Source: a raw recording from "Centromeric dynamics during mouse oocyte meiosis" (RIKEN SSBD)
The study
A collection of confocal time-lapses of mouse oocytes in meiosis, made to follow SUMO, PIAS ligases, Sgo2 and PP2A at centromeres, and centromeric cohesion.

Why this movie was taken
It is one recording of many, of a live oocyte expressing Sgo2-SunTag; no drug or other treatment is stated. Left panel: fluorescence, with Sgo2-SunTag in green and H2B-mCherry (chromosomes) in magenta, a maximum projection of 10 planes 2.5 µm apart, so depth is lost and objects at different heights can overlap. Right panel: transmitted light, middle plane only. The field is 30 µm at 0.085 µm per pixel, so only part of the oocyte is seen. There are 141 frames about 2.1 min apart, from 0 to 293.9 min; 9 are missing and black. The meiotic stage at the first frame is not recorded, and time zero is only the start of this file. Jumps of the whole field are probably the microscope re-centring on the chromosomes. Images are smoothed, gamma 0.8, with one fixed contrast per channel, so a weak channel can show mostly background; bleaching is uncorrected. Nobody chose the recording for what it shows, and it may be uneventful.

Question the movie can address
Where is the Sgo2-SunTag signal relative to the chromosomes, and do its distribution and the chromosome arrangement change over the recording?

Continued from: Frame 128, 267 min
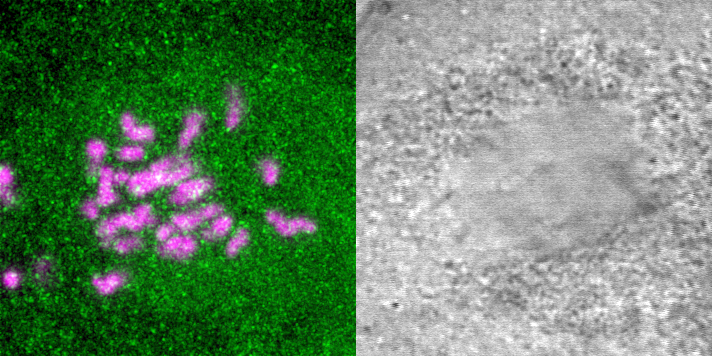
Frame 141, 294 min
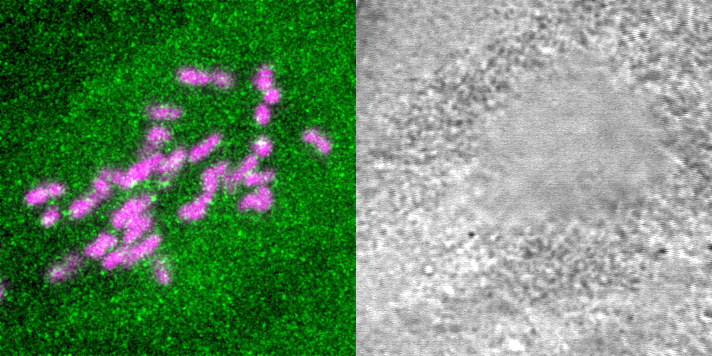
The oocyte loses its partial equatorial order and ends the recording without a metaphase II plate or two sets, so the sorting I described at 235–267 min did not hold. The rods still stack side by side at 271 min, become a looser, branching group by 281 min, and by 290–294 min most of the central ones lie in oblique files, many end to end, with others scattered over about 25 µm. About 208 min have now passed since the chromosomes came apart, roughly three times the 70 ± 20 min reported elsewhere (PMC6680117). Spindle microtubules probably still orient the rods, while unstable kinetochore attachments may prevent balance at an equator. Some rods now lie beyond the granule-poor zone, perhaps outside the main spindle or at another depth. Roughly 25 to 30 bodies remain, so a few sisters may have parted, but overlap and lobed pairs keep this open.

Sgo2-SunTag marks rod ends strongly at 275 min, is weaker at 281 min, and reappears at ends and junctions at 286 and 294 min. This supports a persistent, probably centromeric pool in meiosis II, without any test of cohesin protection. The cytoplasmic pool has meanwhile grown brighter throughout the last 100 min, so each focus now stands over a higher background.

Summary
The oocyte divides its chromosomes in two steps: separase cuts arm cohesin at anaphase I, while Sgo2-PP2A is known to protect centromeric cohesin so that sisters stay paired until meiosis II. The movie begins with about 17 distinguishable chromosome bodies, probably in metaphase I. Bivalents come apart from 2–4 min, two sets are clear by 8 min, and after a few rods lag at 10 min a chromosome-free gap of about 11 µm opens by 15 min. By 27 min cytokinesis is pinching off the first polar body. The oocyte's chromosomes then gather into a compact mass from about 40 to 82 min, crescent-shaped at 63 min and swelling to a bar by 78 min, which matches interkinesis. They come apart from 86 min, which matches the start of prometaphase II, about 80 min after anaphase I onset in other work (PMC6680117). They then gather and disperse repeatedly, with partial equatorial order at 235–267 min, and end spread over about 25 µm. No metaphase II plate or anaphase II appears. Prometaphase II lasts over 200 min here against 70 ± 20 min reported. Unstable attachments or a poorly organised spindle could explain this, but neither is labelled.

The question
Largely answered. Most Sgo2-SunTag is cytoplasmic. About 16 weak foci mark chromosome ends and edges at 0 min; they fall to about 3 by 4 min and to background by 6 min as homologs part, while the cytoplasm keeps its level. They stay near background through anaphase I and the compact stage, return from 97–99 min, and reach about 23 by 105 min at rod ends and junctions, matching the near-terminal centromeres of mouse chromosomes. A sibling oocyte filmed through anaphase I shows the same loss and return more sharply, and published work reports it for Sgo2 (PMC12436617), so unloading and reloading is the likely reading. Without a centromere marker the placement is inferred, and focus affects single frames. After about 190 min foci stand out less as the cytoplasmic signal climbs; the steady part of that rise also occurs in the three sibling oocytes, probably from continued synthesis of the tagged protein, although the abrupt step at 185–191 min may be a change of depth. Cohesin protection is not tested.

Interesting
1. The oocyte leaves interkinesis on schedule but never forms a metaphase II plate. I am sure that no plate forms; the cause is open. Two sibling oocytes also scatter after a compact stage and end their recordings unaligned, which points to a shared cause, such as excess tagged Sgo2, culture or imaging stress. The 25–30 bodies late on could also include prematurely separated sisters, which cannot bi-orient normally, or lobed pairs counted twice. Test: label tubulin and centromeres, count sisters in 3D, and compare oocytes without Sgo2-SunTag and unimaged siblings.

2. Sgo2-SunTag returns about 11–13 min after the chromosomes separate, although it is plentiful in the cytoplasm throughout. Supply is therefore unlikely to limit the return; a recruiting signal such as Bub1-dependent H2A phosphorylation may reappear then. I am fairly sure of the return and less sure of the lag, since the foci are weak. Test: follow Bub1 and phosphorylated H2A from anaphase I into prometaphase II, and inhibit Bub1 or Mps1 in interkinesis.

3. Polar-body chromatin first forms dense masses, then loosens into separate condensed bodies (139–191 min), without Sgo2-SunTag foci above background. I am fairly sure of the loosening. The missing foci could reflect little inherited Sgo2, absent recruitment or depth. Test: immunostain endogenous Sgo2 and phosphorylated H2A in both cells.

